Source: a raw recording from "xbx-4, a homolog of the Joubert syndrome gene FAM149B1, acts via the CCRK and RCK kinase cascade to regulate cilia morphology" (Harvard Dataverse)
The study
The authors film GFP-tagged XBX-4 in sensory cilia of live worms, wild type or dyf-18 mutant (DYF-18 is the worm CCRK kinase), in AWA, amphid (head) and phasmid (tail) neurons. The deposit also holds kymographs and particle velocities.

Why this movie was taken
It is one of several dyf-18 phasmid recordings in a collection made to examine XBX-4 movement in cilia. All recordings were deposited, including those filed as not moving or discarded; which group this one belongs to is not stated. It shows a live tail, single plane, one channel (488 nm). Grey is XBX-4::GFP, expressed from the xbx-4 promoter (promoter and tag order inferred from the file name). Dendrites and tissue autofluorescence may also appear; no structure is labelled. 273 frames, 0.301 s apart, 0 to 81.8 s; 0.133 µm per pixel, field about 68 µm wide. No stimulus is recorded; age, immobilisation and orientation are unknown. Light smoothing, fixed contrast with gamma 0.5 (brightest spots may clip), no bleach, drift or focus correction; brightness is not comparable between movies.

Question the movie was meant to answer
In a dyf-18 mutant, where is XBX-4::GFP in the phasmid cilia, and does any of the signal move along them over time?

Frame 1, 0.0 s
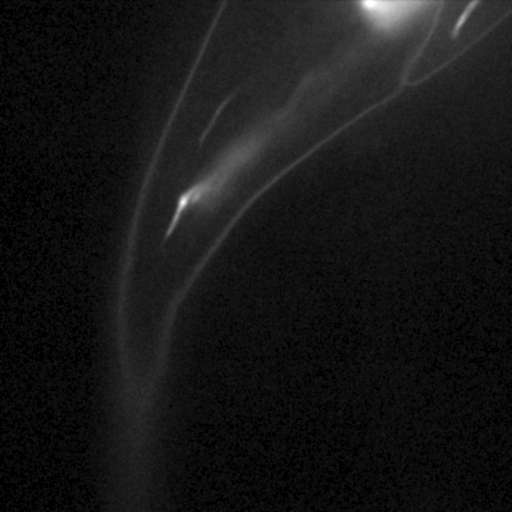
The phasmids are paired sensory organs in the worm's tail. In each, the PHA and PHB neurons send a dendrite back from a lumbar cell body, and their cilia lie in a channel formed by sheath and socket glia. Intraflagellar transport (IFT) maintains these cilia. In wild-type worms, kinesin-II and OSM-3 carry trains outward at roughly 0.7 µm/s along the middle segment, OSM-3 alone runs faster distally, and dynein-2 returns them. DYF-18/CCRK, with the related kinase DYF-5, restrains cilium length and influences IFT. This recording asks where XBX-4 goes without normal DYF-18 function, and whether it travels.

XBX-4::GFP is already inside a cilium here. It is most concentrated at a compact spot where the dendrite meets the cilium, probably the ciliary base, and continues about 5–6 µm toward the tail tip, fading distally. Loss of the kinase therefore has not excluded XBX-4 from this cilium. A blurred dendrite leads anteriorly toward a bright, probable cell body, and a fainter spot beside the dendrite ending may be the partner neuron's base. The body outline is probably cuticle autofluorescence, and two isolated streaks remain unidentified. One frame cannot distinguish moving trains from a static pool.

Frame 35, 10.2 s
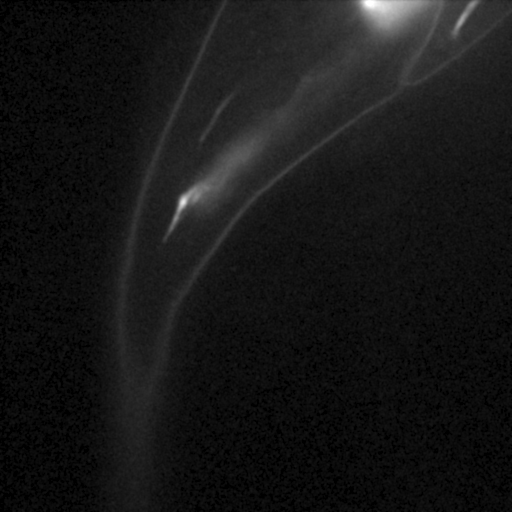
XBX-4 keeps its overall arrangement over these ten seconds: the probable ciliary base remains its main concentration and holds its position. The change is in the distal shaft. At the start XBX-4 was dense out to about 4.5 µm; within three seconds the stretch 4–5 µm from the base lost roughly 40% of its signal, while the last labelled micrometre, 5–6 µm out, rose and was highest at about 4–5 s. The faint distal limit moved only from about 5.6 to 5.9 µm. The cilium itself has probably not grown, because axonemes do not lengthen that fast and then hold still.

This pattern would fit a distal accumulation of XBX-4 moving about a micrometre outward, at IFT-like or slower speed, as the recording began. A slight tilt or bend of the tip could look the same, and no packet stands out clearly enough to be followed from the base. A large steady pool could hide weak trains. The persistent base signal suggests retention or balanced exchange there.

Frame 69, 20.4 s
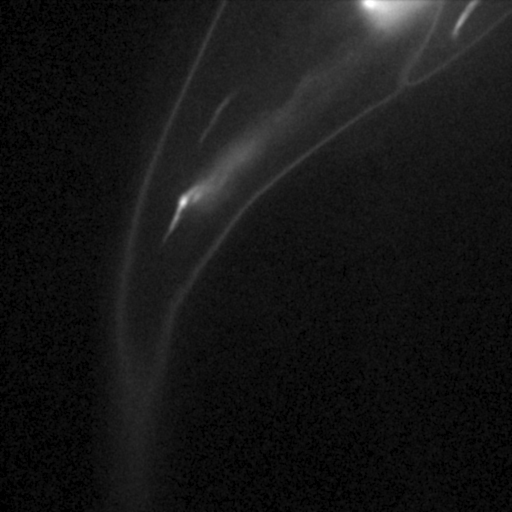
XBX-4 keeps its main pool at the probable ciliary base, whose length along the cilium is unchanged, but its profile along the shaft shifts modestly late in this interval. From about 17 s, XBX-4 thins about 4–5 µm from the base, so the clearly labelled shaft drops off near 4 µm, while the last labelled micrometre beyond it is hardly affected. That distance roughly fits the end of the doublet-microtubule middle segment in other *C. elegans* channel cilia, so XBX-4 may be less abundant on the thinner distal singlets. Without an axoneme or segment marker, this is a guess, and a similar thinning was already present at about 3–7 s.

The labelled end stays near 5.9 µm, so there is no sign of growth. A gap between successive loads of XBX-4 would also leave the distal shaft thin, but no packet can be followed outward or back through this interval, and a small focus change remains plausible.

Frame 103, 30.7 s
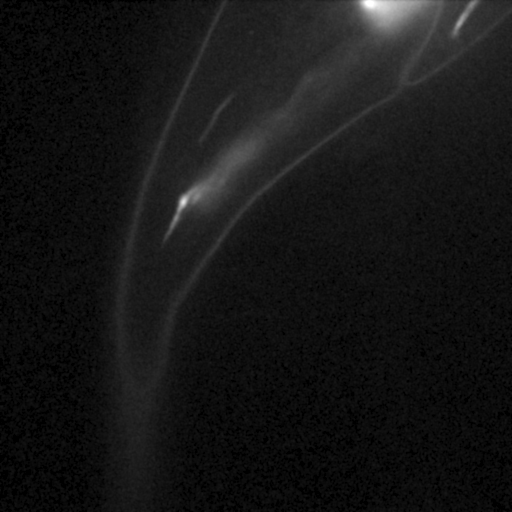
XBX-4 now begins to move outward along the shaft, while most of it stays concentrated at the probable ciliary base. From about 23 s a weak band of extra XBX-4, starting a little over 1 µm from the base, drifts toward the tip at roughly 0.3 µm/s and is about 4 µm out by 31 s. The thin stretch 4–5 µm from the base refills over the same seconds, gaining about 40%, so the abrupt drop there gives way to a gradual decline. A fixed boundary between doublet and singlet microtubules should not disappear in ten seconds, so this weakens my earlier guess that the step marked the end of the middle segment.

Outward drift and distal refilling together suggest that IFT is delivering XBX-4, slowly compared with the roughly 0.7 µm/s of wild-type middle-segment trains. The band is only a few per cent to a tenth above the standing pool, so a small focus change could still contribute. The labelled end remains just under 6 µm from the base, giving no sign of growth or shortening.

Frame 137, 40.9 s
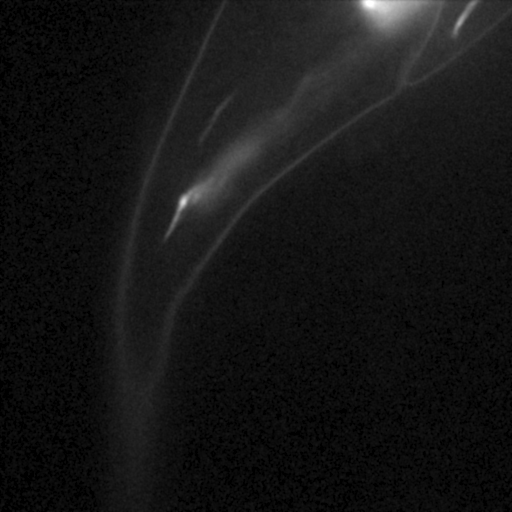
XBX-4 keeps its two main populations, a dense pool at the probable ciliary base and a weaker one along the shaft, but the shaft population is not still. The earlier band runs on into the distal shaft by about 34 s. Close behind, a second weak band leaves the region about 1 µm from the base at around 34–35 s and drifts outward at about 0.3 µm/s, so that it is in mid-shaft by 41 s. By then the distal shaft, 4–5 µm out, is relatively richer in XBX-4 than it was at 20 s. The labelled end stays within about 0.1 µm of 5.8 µm, so the cilium is neither lengthening nor shortening.

A second outward band supports slow IFT as the carrier and makes a gap between loads a better explanation of the thin stretch at 20 s. Each band is faint against a large steady pool, so most XBX-4 is probably tethered or diffusing at any moment, with only a fraction riding outward. Retrograde return is not clear in this interval.

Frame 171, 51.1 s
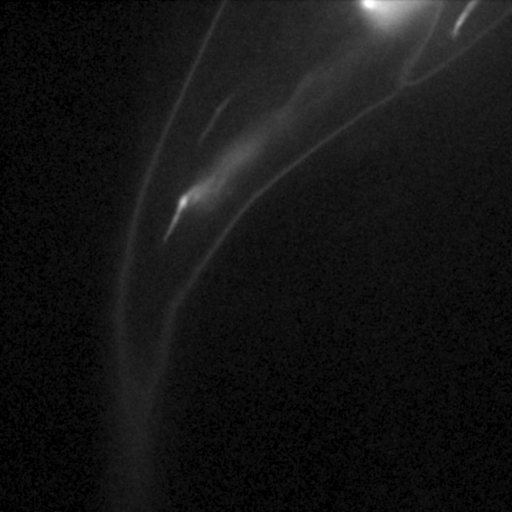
XBX-4 keeps its pool at the probable ciliary base, and the outward band seen earlier carries on through the shaft, from mid-shaft at 41 s to about 4.4 µm at 48 s. Over 40–46 s a second feature runs the other way: a patch of XBX-4 about 5 µm from the base shifts inward to about 3.3 µm, at roughly 0.3 µm/s, crossing the outward band. This could be dynein-2 returning XBX-4 from the distal end, but it is a single, barely significant event and blurs with the band it meets. Afterward the distal shaft is relatively thin again.

A slightly denser stretch 2–2.5 µm from the base is a standing feature, present since the start, so it probably marks a local binding site or a bend through focus rather than moving cargo. The faint distal spot at about 5.4 µm has been more distinct since about 34 s, which would fit XBX-4 collecting where outward trains end, though that is a guess. The base pool is dimmer, and the proximal shaft has dimmed by a similar fraction, which bleaching would explain without net XBX-4 export.

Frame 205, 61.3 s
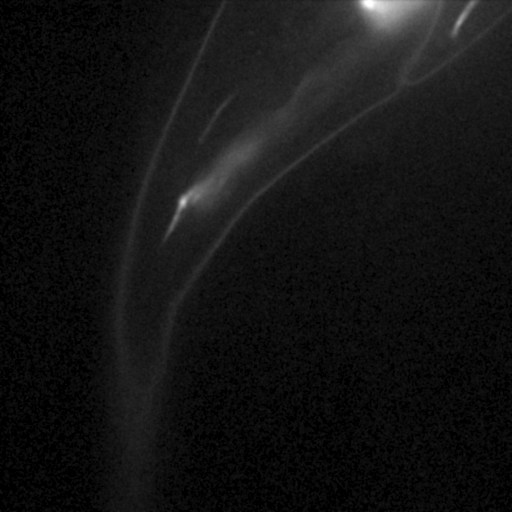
XBX-4 travels outward along this cilium in the clearest packet so far. The packet leaves the shaft just beyond the base, a little over 1 µm out, at about 52–54 s and moves steadily toward the tip at about 0.29 µm/s, reaching 2.4 µm by 57 s and about 4 µm by 61 s. It stands roughly a sixth above the local average, and the probable ciliary base stays put while it passes, so neither drift nor a focus change explains it well. Constant speed in one direction over several micrometres is what a motor would produce; diffusion would broaden the packet instead. IFT is the likely carrier, although no motor is labelled.

This is less than half the roughly 0.7 µm/s typical of wild-type middle-segment trains. Loss of DYF-18 could slow IFT or its loading, but one mutant cilium cannot show that. The dense pool at the base and the steady shaft population remain, so only a minority of XBX-4 is moving at once. The faint distal spot is weak at the end of the interval, which looks like flicker rather than loss. The labelled end has not moved.

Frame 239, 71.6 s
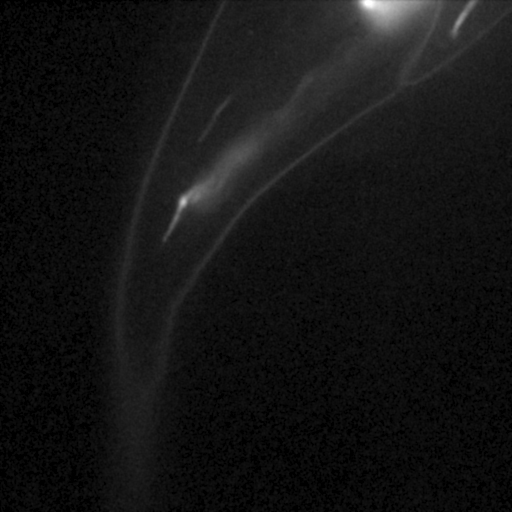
The XBX-4 packet completes its run to the distal shaft. From about 4 µm out at 61 s it continues at nearly the same 0.3 µm/s, reaches 4.7 µm at 64 s and slows as it comes to about 5.2 µm at 67 s. A weaker packet appears to follow it through mid-shaft a few seconds behind. After the first packet arrives, XBX-4 near the tip increases: the last labelled micrometre, 5–6 µm from the base, holds its signal while the rest of the cilium dims, so its share relative to mid-shaft rises by about a third. The distal spot there brightens in step.

Arrival followed by distal enrichment supports transport delivering XBX-4 to the end of the labelled shaft, and makes an unloading or turnaround zone a more likely meaning for the distal spot. No inward packet is seen leaving it, so return may be slower, more diffuse or carried by packets too faint to resolve. The labelled end stays near 5.8 µm, with no sign of growth or shortening, so delivery is not adding measurable length on this timescale.

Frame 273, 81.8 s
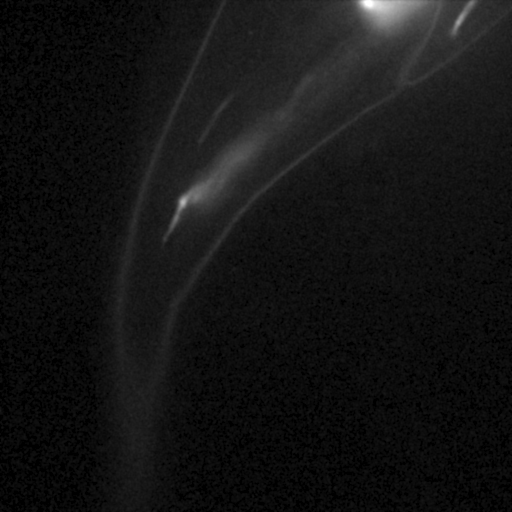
XBX-4 ends the recording with a dense pool at the probable ciliary base, a weaker population along the shaft and a distal share that is still higher than at the start. That distal enrichment lasts through the mid-70s and then eases slightly by about 81 s, as the distal spot becomes less distinct, so XBX-4 may be dispersing or leaving the tip region. No inward packet accounts for it, and no new outward packet stands out clearly in these last seconds. The slightly denser stretch about 2–2.5 µm from the base is the same standing feature as before. Very faint signal continues a little beyond the distal spot, as it has since the start, so the spot may not mark the true ciliary tip.

Over 82 s, this *dyf-18* cilium retained most of its XBX-4 in place while moving a fraction of it outward, most clearly in the packet of 53–67 s at about 0.3 µm/s. Directed transport of XBX-4 therefore continues here without normal DYF-18 function. Whether it is slower or rarer than in wild type cannot be judged from one mutant cilium.

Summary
PHA and PHB, the phasmid neurons, extend sensory cilia into glial channels in the tail. In other work, IFT motors build and maintain such cilia, and DYF-18 acts with DYF-5 to restrict ciliary length, partly by modulating IFT (PMC9391949). In this *dyf-18* worm, XBX-4::GFP occupied one cilium from 0 s, with a dense pool at the probable base and a weaker population along about 5.8 µm of shaft.

That arrangement lasted 82 s, but part of the shaft population moved. XBX-4 thinned 4–5 µm from the base at about 17–21 s, then refilled as weak bands drifted outward at about 0.3 µm/s from 23 s and again from 34–35 s. One possible inward patch crossed the shaft at 40–46 s. The clearest event was a packet that left the proximal shaft at 52–54 s and reached about 5.2 µm at 67 s, at about 0.29 µm/s. The distal micrometre then held a larger share of XBX-4 until it eased near 81 s. The base and proximal shaft dimmed together by 40–50%, probably largely through bleaching, and the cilium neither grew nor shortened.

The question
Where: XBX-4 concentrates at the probable ciliary base and continues along the shaft from 0 to 81.8 s, so loss of DYF-18 did not exclude it from this cilium. A second, weaker spot may be the partner's base.

Movement: yes, some of the signal moves. The packet at 53–67 s runs steadily outward over about 4 µm, while the base stays still and the cuticle shows no such directional motion. Fainter outward bands at about 23–34 and 35–48 s also exceed chance. Inward movement is not established; the 40–46 s patch is the only candidate. Most XBX-4 remained in the steady pools.

About 0.3 µm/s is slow compared with the roughly 0.7 µm/s of wild-type middle-segment IFT. Another *dyf-18* recording also showed slow outward bias, at about 0.1–0.2 µm/s, and one of two wild-type recordings showed a weak outward bias that was strongest near 0.7–1 µm/s. With so few cilia, the difference cannot be attributed to losing DYF-18.

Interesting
1. XBX-4 packets move outward at less than half the usual IFT speed. Trains may be slowed without DYF-18, for instance if kinesin-II remains engaged or OSM-3 is less active, or XBX-4 may attach only intermittently. The motion is clear for one packet; the cause is a guess. Two-colour imaging with OSM-3 or an IFT-B protein, in many wild-type and *dyf-18* cilia, would test this.

2. The distal micrometre kept its signal while the rest of the cilium dimmed, and its share rose after the packet arrived at 67 s. XBX-4 may be delivered faster than it returns, giving mild tip accumulation; a change in tip focus is an alternative. Confidence is moderate to low. Photobleaching the tip and following recovery and loss would distinguish these.

3. Only one cilium is clearly labelled, while the probable partner base, about 2 µm away, shows no distinct shaft. PHA and PHB may differ in XBX-4 level or entry, or the second cilium may lie outside the focal plane. The asymmetry is clear, but its cause is not. Z-stacks with PHA or PHB markers would distinguish these.

